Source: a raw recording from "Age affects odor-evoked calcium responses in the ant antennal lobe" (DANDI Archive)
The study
The authors image odour-evoked calcium in the antennal lobe of living clonal raider ants (Ooceraea biroi), to ask whether odour coding differs between ants about two weeks old (nurse-like) and about two months old (forager-like). Ants received five general odorants, two alarm pheromones or paraffin oil solvent; odours were at 3% or 48%.

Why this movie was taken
It is one trial of that collection, not chosen for what it shows. A 61-day-old worker (clonal line B; ie1-DsRed, ObirOrco-QF2, 15xQUAS-GCaMP6s) was given 48% isopropanol, a general odorant, triggered from 2.4 to 7.4 s. GCaMP6s reports calcium in Orco-positive olfactory sensory axons in the glomeruli. Two-photon, right antennal lobe; up is lateral, right is anterior. Top row: mean of 4 planes 25-70 µm deep; bottom: 4 planes 85-130 µm deep. Left: fluorescence, contrast set per row; right: dF/F against the first 3 volumes (dark grey none, brighter a rise, black a fall). 40 volumes, 1.21 s apart, 0 to 47.18 s; 0.385 µm per pixel. Only 8 of 33 planes are used, so some glomeruli are missed. Planes are aligned in x and y only: depth shifts can cause flicker or mottling, and bleaching slow dimming.

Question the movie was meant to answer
Does calcium in the glomeruli change around the isopropanol stimulus in this older ant, and if so where, when and for how long?

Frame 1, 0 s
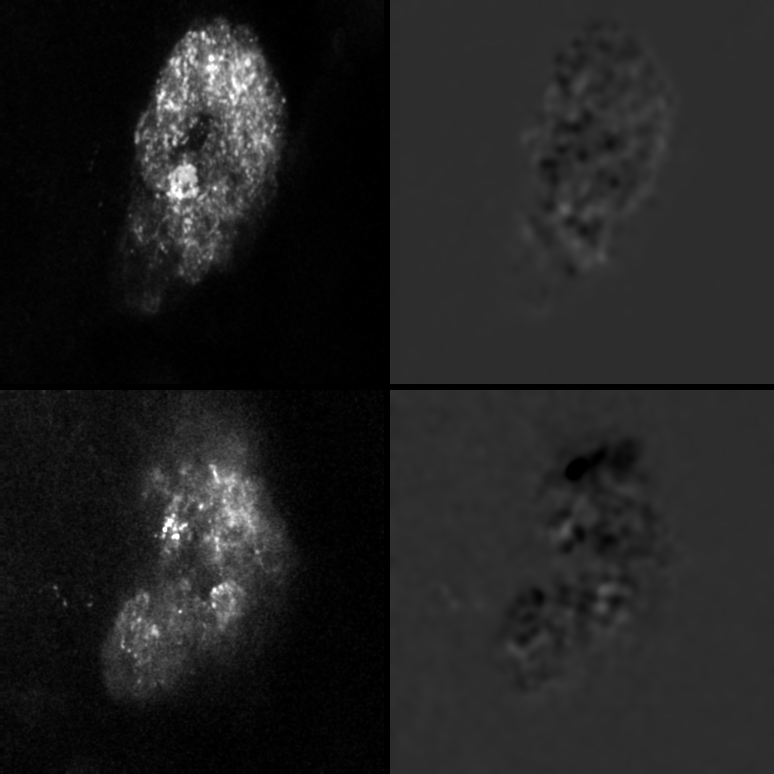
The Orco-positive sensory neurons are at their pre-odour baseline, with isopropanol still 2.4 s away. Their cell bodies lie in the antenna, and only their axon terminals are seen here, packed into the glomeruli of the right antennal lobe. In insects generally, neurons expressing the same odorant receptor converge on one or a few glomeruli. When an odorant opens receptor-Orco channels in the antenna, spikes travel down the axons and calcium enters the terminals, so GCaMP6s reports input to the lobe. The trial asks which glomeruli isopropanol recruits in this older, forager-age ant, and for how long.

At rest, the terminals fill most of the superficial lobe with grainy fluorescence around an unlabelled gap, probably a tract or core neuropil lacking Orco axons. One compact glomerulus medial to that gap is brighter, as are a deeper glomerulus and a lateral cluster of puncta; this could mean higher resting calcium, more reporter or denser terminals.

The dF/F map shows only fine, mixed rises and falls, apart from a strong dip in the deep lateral lobe. Because this volume belongs to its own baseline, that dip means the site was dimmer now than in the next two volumes, through spontaneous activity or a depth shift, and it cannot be an odour response.

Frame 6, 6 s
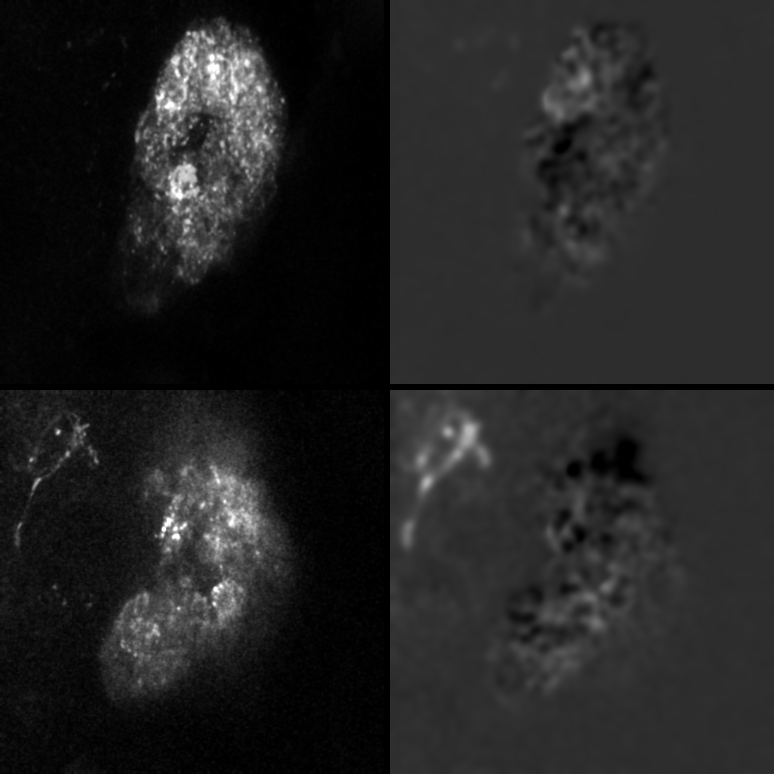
During the isopropanol pulse, a thin, beaded, branching neurite lights up posterior to the lobe, beyond the glomeruli. It is absent at 4 s, visible along its whole length at 5 s and stronger at 6 s. Calcium has probably risen along a sparsely labelled neuron, since one or more spikes would brighten the whole arbor together. Its location argues against ordinary sensory terminals; off-target reporter expression is a possible explanation. The neuron could be answering the odour directly, or reflecting airflow, arousal or movement. In some other recordings of this dataset, including one at 3% isopropanol, posterior fibres also brighten at about 5 s, so the trigger may not be specific to this odour.

The lobe shows no broad recruitment. A patch of terminals in its superficial posterolateral part, about 20 µm across and so wider than the compact glomerulus, rises by roughly 15% at 6 s. That makes it a candidate group of isopropanol glomeruli if the rise persists.

Elsewhere the mixed rises and falls, including the deep lateral dip, resemble those at 0 s, which now favours a depth shift over spontaneous activity for that earlier dip. The neurite was invisible in that similar state, which favours calcium over a shift.

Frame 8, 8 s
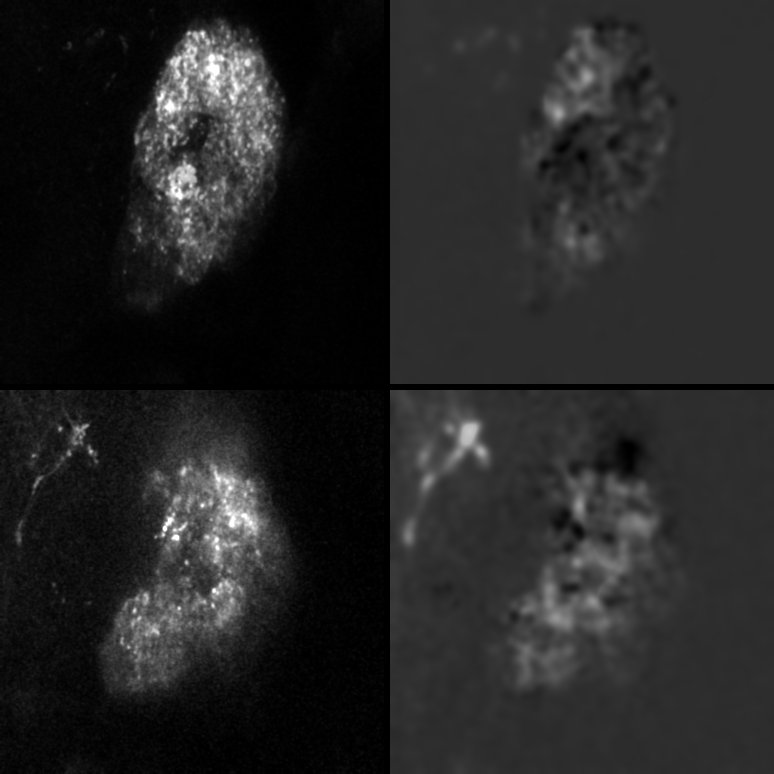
Calcium is probably still building in the candidate group of superficial posterolateral terminals as the isopropanol pulse ends at 7.4 s. Their rise persists, spreads to nearly 30 µm and reaches about 20% by 8 s, as expected if their receptor neurons keep firing and GCaMP6s lags calcium. The rest of the superficial lobe stays close to baseline, apart from a smaller medial patch that also rises by 8 s.

Deep terminals now brighten more widely, through the middle and medial lobe and most strongly, by about 25%, in a distinct anterolateral patch. The fine pattern of deep puncta is much as it was at 0 and 5-6 s, when this rise was absent, so a depth shift alone is a poor explanation. The deep rise is therefore probably later or broader odour input. The lateral dip remains, and a small shift could still distort its edges.

The neurite outside the lobe remains bright but is just past its peak at 6-7 s. Its finer posterior branches dim slightly more than the main branch point, a difference too small to argue against calcium rising and falling through the whole arbor together.

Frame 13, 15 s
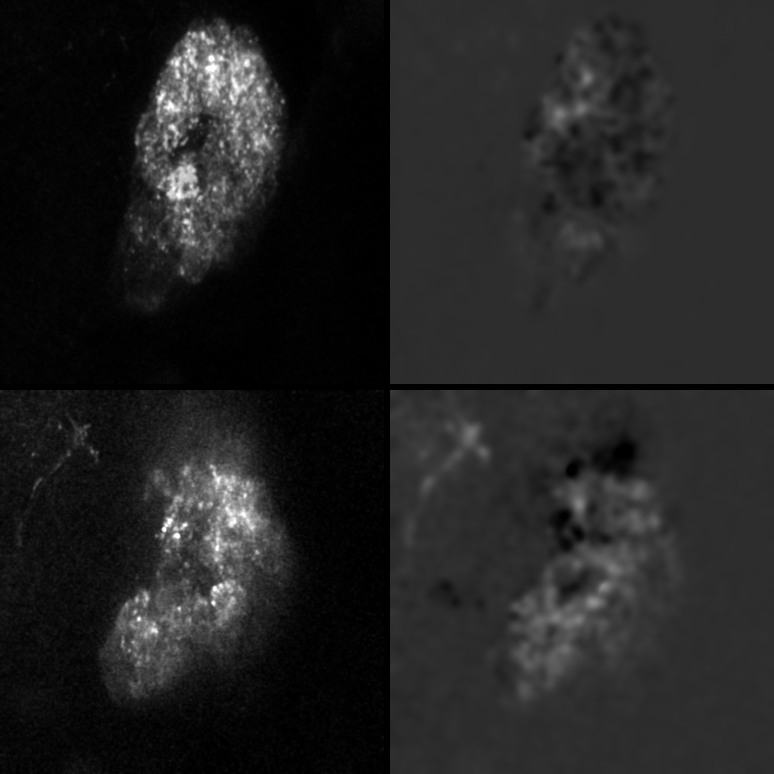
Calcium input to the superficial posterolateral terminals is probably subsiding now that isopropanol is off. Their rise weakens from 10 s and is less than half its peak by 15 s, with a small focus lateral to the unlabelled gap persisting longest; the superficial medial patch also fades. A rise during the pulse followed by slow decline fits a weak odour response, with lingering odorant or slow calcium clearance as possible reasons for the tail. In fly receptor axons, odour-evoked calcium changes can likewise outlast the stimulus (PMC5960692).

The neurite outside the lobe dims at the same rate along its main branch point, medial process and posterior branches, to about a third of peak by 15 s. This parallel decline fits falling calcium after activity, although several seconds is long for GCaMP6s after brief firing, so some continued spiking is possible.

The deep anterolateral rise peaks near 10 s and also falls to about half by 15 s, in step with the superficial terminals, which supports odour input there. The middle of the deep lobe behaves differently: it rises again slightly by 15 s, with bright and dark edges side by side around the compact glomerulus, while the lateral and posterior dips grow. A depth shift probably contributes to that part.

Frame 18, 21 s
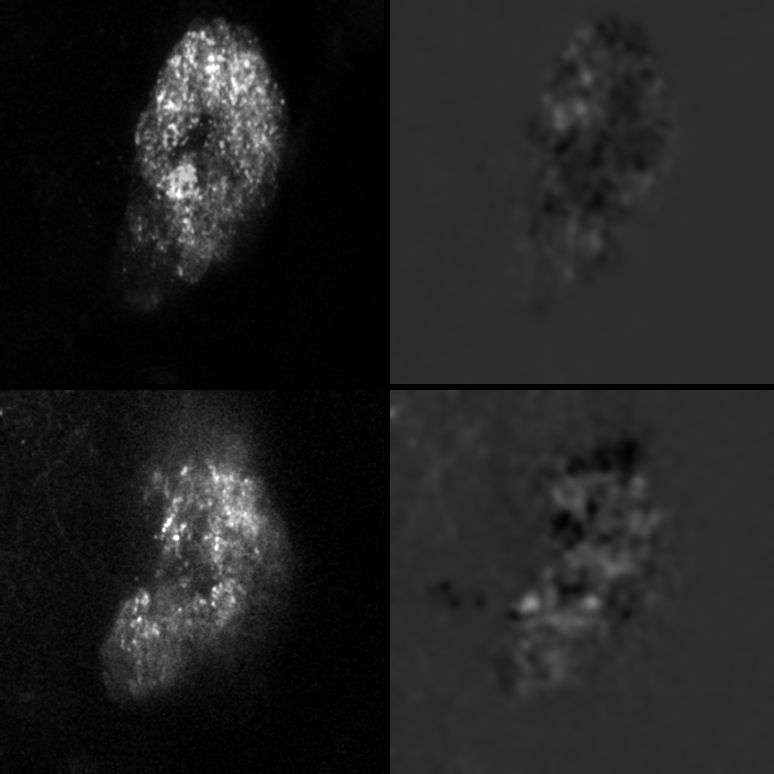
The neurite outside the lobe has all but vanished by 21 s, about 13 s after the odour ended. Its segments keep fading together with a time constant of about 4 s and retain some 6% of their peak, as expected if calcium is clearing from one neuron after activity. At 18-19 s other thin processes appear beside it, and a bright spot grows at the posterior edge by 21 s. These processes are far fainter than the arbor was, so slow drift of tissue through the sampled depths may reveal them without accounting for the arbor's smooth decline.

The superficial posterolateral terminals go on declining, to about half their level at 15 s, and only scattered foci remain raised. This steady fall fits a fading response better than a plateau of sustained input.

The deep terminals lose much of their broad rise by 21 s, with the anterolateral patch down to about 7%, at a pace like that of the superficial terminals. The lateral dip shrinks too and the compact glomerulus loses its outline again, so small depth changes probably overlie the fading rise.

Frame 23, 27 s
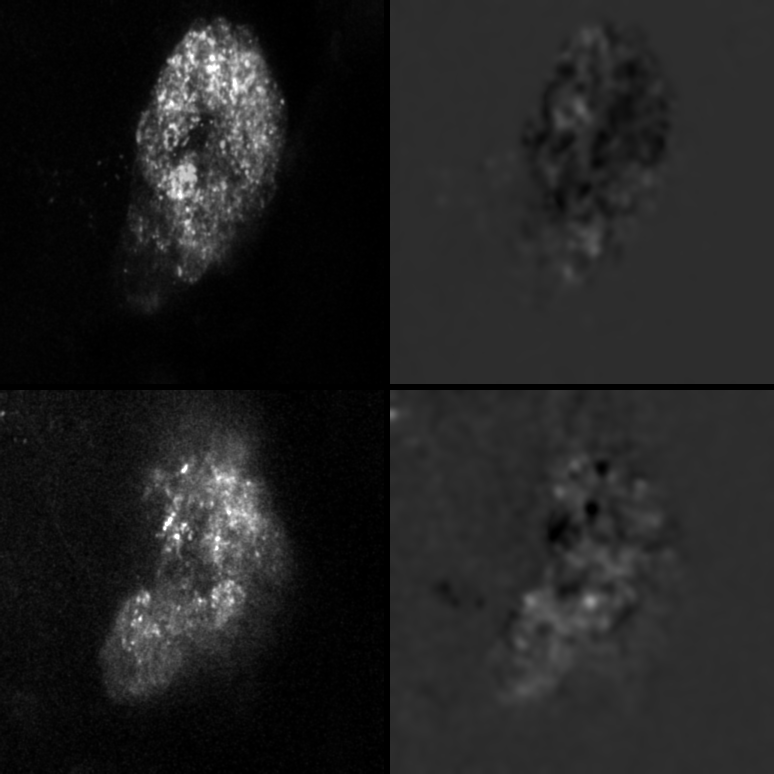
The lobe shows no new odour-driven calcium input some 14-20 s after isopropanol ended. The superficial posterolateral terminals return to baseline on average by about 22-25 s and contract to a faint focus lateral to the unlabelled gap, while neighbouring terminals, especially anteriorly, dim below baseline. The candidate response is therefore nearly spent, although bleaching or depth drift could deepen the surrounding fall. A weak superficial medial rise persists, too late and too steady to assign to the odour with confidence.

In the deep lobe, the lateral dip strengthens abruptly at 23 s and largely clears by 25 s, leaving small dark foci. Such a swing within a few volumes, while the middle and medial terminals stay mildly raised, points to tissue moving through the planes. At 23 s the deep puncta again look much as they did at 6-12 s, yet neither the branching neurite nor the strong anterolateral rise comes back. Depth alone therefore does not explain those earlier signals, and calcium fits them better.

The faint curved fibre posterior to the lobe, already visible at 18-19 s, remains, and scattered puncta beside the superficial lobe come into view, probably through slow drift. The deep compact glomerulus regains its outline, so its bright focus is probably structural.

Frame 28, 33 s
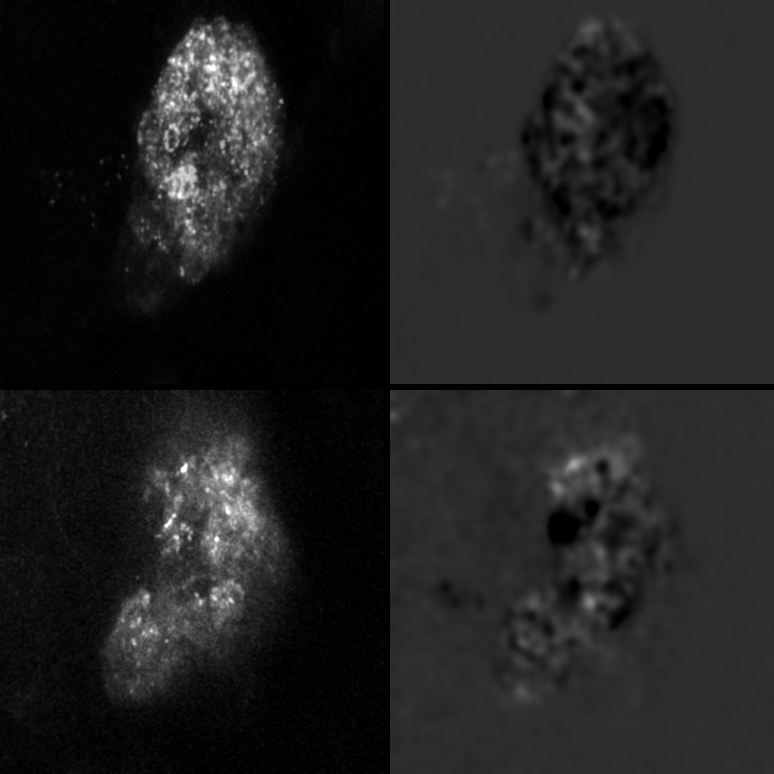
The whole lobe most likely shifts in depth again, and no new odour input is evident 20-25 s after isopropanol ended. Between 27 and 28 s, terminals at the far lateral edge of the deep lobe, the site of the earlier dip, brighten by about 20%. Over the same seconds a separate compact hole deepens in the posterior cluster of bright puncta, and both persist to 33 s. The superficial terminals become mottled, most strongly around 30 s and less so by 33 s, and the deep compact glomerulus gains a bright posterior side and dark anterior edge. Different glomeruli changing together, with paired gains and losses, fits moving tissue better than receptor firing. Muscle contraction or haemolymph movement might shift the brain this way, though a spontaneous lateral calcium rise cannot be excluded.

The easing of the mottling shows that the tissue moves partly back, while mean superficial fluorescence keeps falling slowly, as bleaching or a lasting depth offset would produce. The candidate isopropanol terminals are reduced to a faint streak beside the unlabelled gap, now hard to separate from this mottling, so any response is effectively over.

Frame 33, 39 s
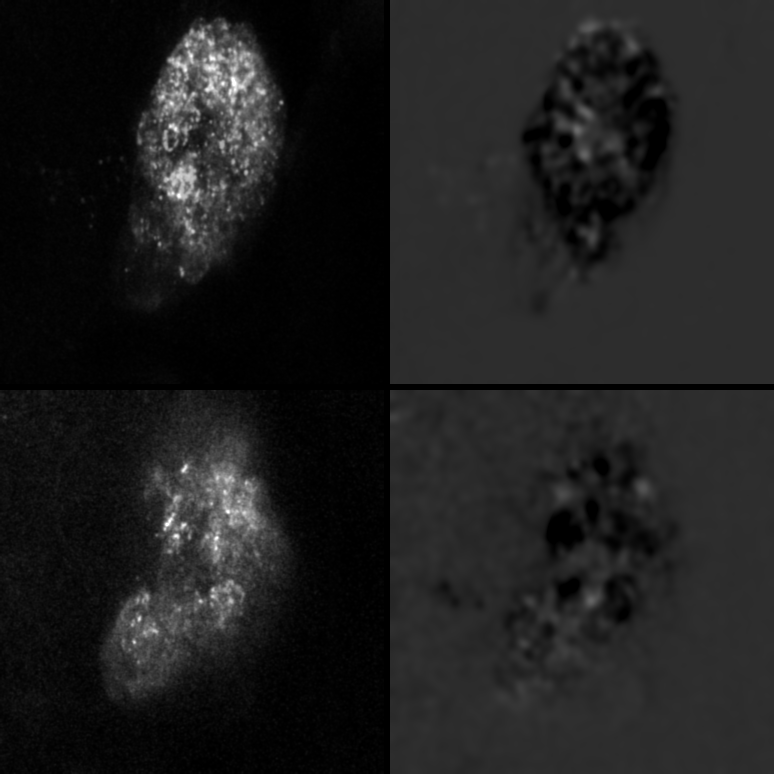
No new isopropanol-driven input appears 26-32 s after the odour ended; the lobe probably still sits away from its starting depth and keeps wobbling. In the deep lobe, terminals at the far lateral edge weaken at 34-35 s, brighten again at 36 s, then fall below baseline by 39 s. Repeated swings within one or two volumes, without renewed odour, fit small movements better than sustained receptor firing, although brief spontaneous calcium rises remain possible.

The hole in the posterior cluster of deep puncta stays dark throughout, so it probably reflects a lasting displacement, whereas the lateral edge reports a faster wobble.

Superficially, terminals around the lobe's rim are darker by 39 s, while the region in and beside the unlabelled gap rises slightly. Rim loss with central gain suggests a changed depth, perhaps with added bleaching. The candidate isopropanol streak lies within this pattern, so its persistence is not good evidence for a prolonged response.

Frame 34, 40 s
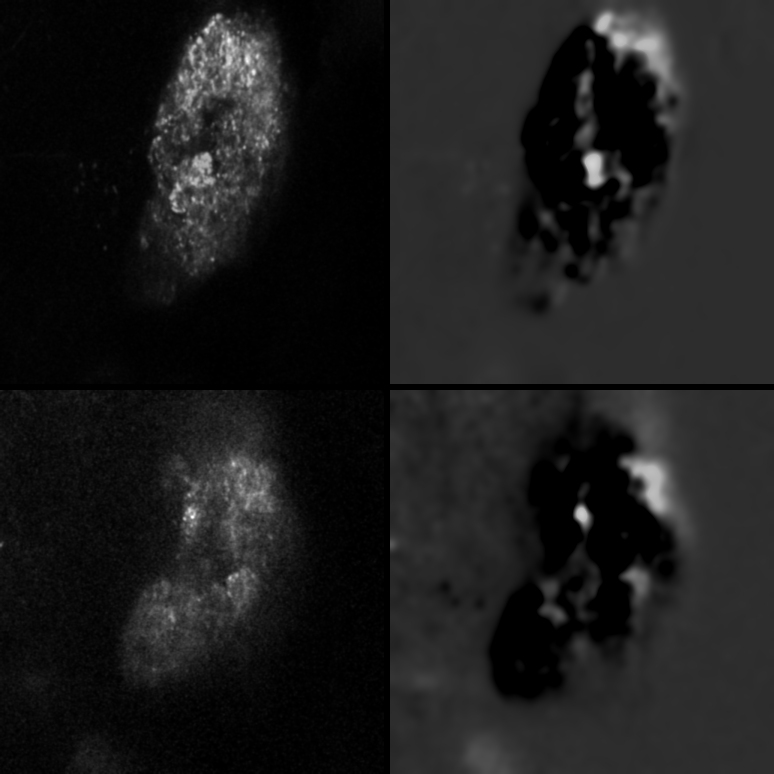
The whole antennal lobe is abruptly displaced within about one volume, some 33 s after isopropanol ended, so this is brain movement and not odour input. In both depth ranges, the compact glomerulus keeps its identity but moves by about 8 µm, anteriorly and laterally. The dF/F rises at the anterolateral rim and at the superficial glomerulus's new position therefore mark terminals arriving where dimmer tissue sat before.

The movement also changes depth or tilt. The lobe's posterior edge moves further than its anterior edge, the cluster of deep puncta shrinks to a single focus, and a hazy structure appears posteromedial to the lobe. The broad dF/F fall elsewhere, averaging about 40% across the lobe, thus reflects terminals leaving their baseline positions, not calcium collapsing or receptor neurons being inhibited.

A contraction of head or gut muscles could push the brain like this, although no muscle is visible. Such a large shift makes the earlier, smaller depth shifts more plausible, but any calcium change in this volume cannot be read.

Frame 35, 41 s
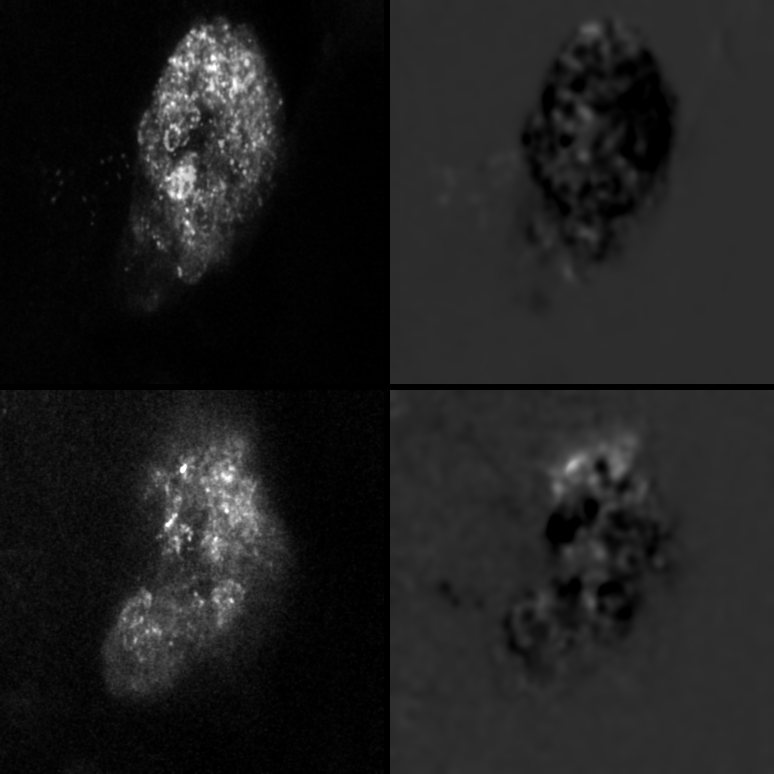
The antennal lobe springs back within one volume, so the jolt at 40 s was a brief, largely reversible movement of the brain. In both depth ranges the compact glomerulus returns posteriorly and medially to within about half a micrometre of where it sat at 39 s, the several deep puncta reappear, and the hazy posteromedial structure fades. The terminals' fluorescence recovers as they return, supporting the view that the broad dF/F fall came from displacement and not lost calcium. A muscle twitch that relaxes would fit this elastic recoil, though no muscle is visible.

The lobe still differs from its starting state, much as it did before the jolt, so an older offset in depth or tilt remains. Superficial terminals stay mottled and mostly below baseline, most strongly anteriorly, while the deep lobe rises along its lateral rim and the posterior hole stays dark. The brightest part of that rise coincides with a bright punctum, so it probably marks terminals brought into the sampled planes. A local calcium rise cannot be excluded, but its timing, about 34 s after isopropanol ended, argues against odour input. No separate rise returns at the candidate superficial isopropanol site.

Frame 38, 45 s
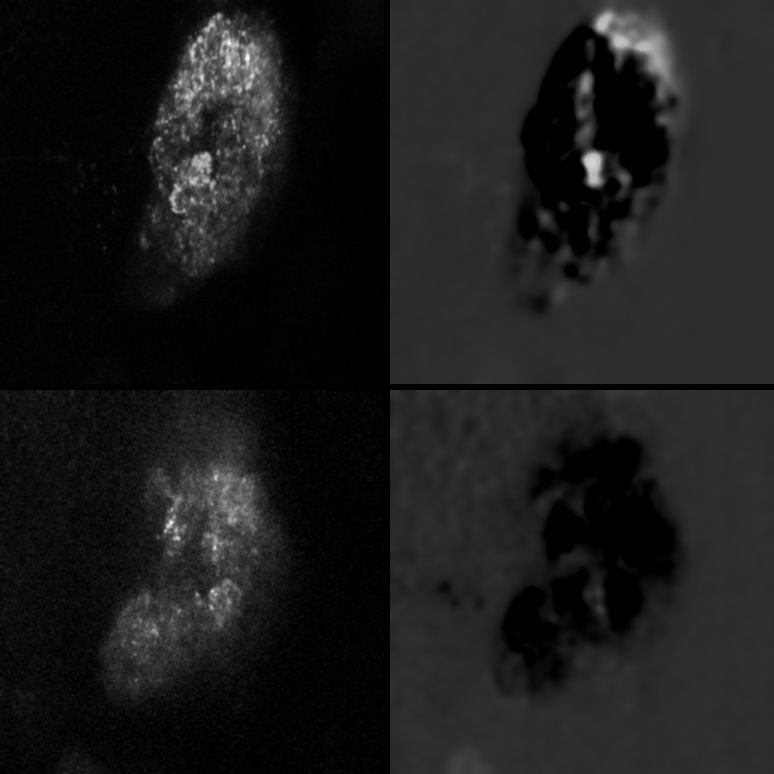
A second brain displacement strikes by 45 s, about 38 s after isopropanol ended, so this is again movement and not odour input. Terminals hold nearly steady to 42 s. By 44 s the deep lateral rise fades and the superficial rim darkens, suggesting a small shift before the large one.

At 45 s the superficial compact glomerulus lies about 8 µm more anterior and lateral, much as at 40 s. Its dF/F rise, like that along the anterolateral rim, marks terminals arriving where dimmer tissue sat. The deep compact glomerulus barely moves in plane, yet puncta at the deep lateral edge vanish, deep terminals dim by about a third and the hazy posteromedial structure faintly reappears. The deep lobe may have shifted mainly in depth or tilt. Alternatively, since planes within a volume are imaged one after another, a brief push could have displaced the superficial planes and spared most deep ones. Superficially, a ring-like outline lateral to the compact glomerulus is lost while another appears posteromedial to it.

A repeat in a similar direction after about 5 s favours recurring muscle contractions, perhaps of head or gut, though no muscle is visible. Calcium in this volume cannot be read.

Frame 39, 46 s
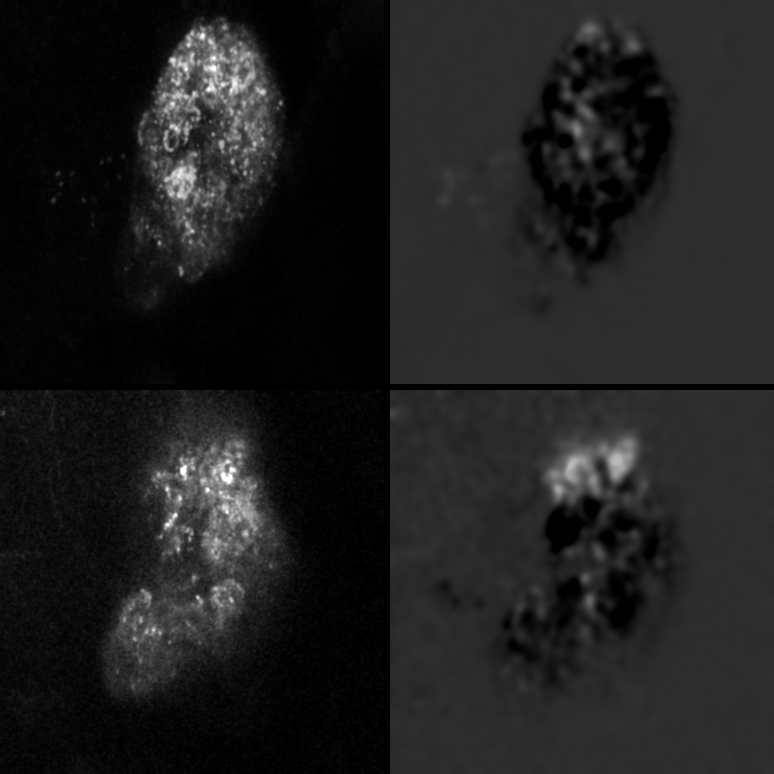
The antennal lobe recoils from its second displacement within one volume, almost repeating the recovery at 41 s, so the brain again behaves like elastic tissue released after a brief push. The superficial compact glomerulus returns posteriorly and medially, the ring-like outline lateral to it reappears, and the hazy structure posteromedial to the deep lobe is gone. Two fast, reversible jolts about 5 s apart strengthen the case for recurring muscle contraction, though the source remains unseen.

The deep lateral terminals switch from a strong dF/F fall to a bright rise as their puncta re-enter the sampled planes, while the posterior hole stays dark. Return to the offset position explains this better than a calcium burst some 39 s after isopropanol ended. Superficial terminals remain mottled and mostly below baseline, so the lobe is back at its offset and not at its starting depth, perhaps with some bleaching. No distinct rise reappears at the candidate posterolateral site, so this recoil adds nothing to the earlier isopropanol response.

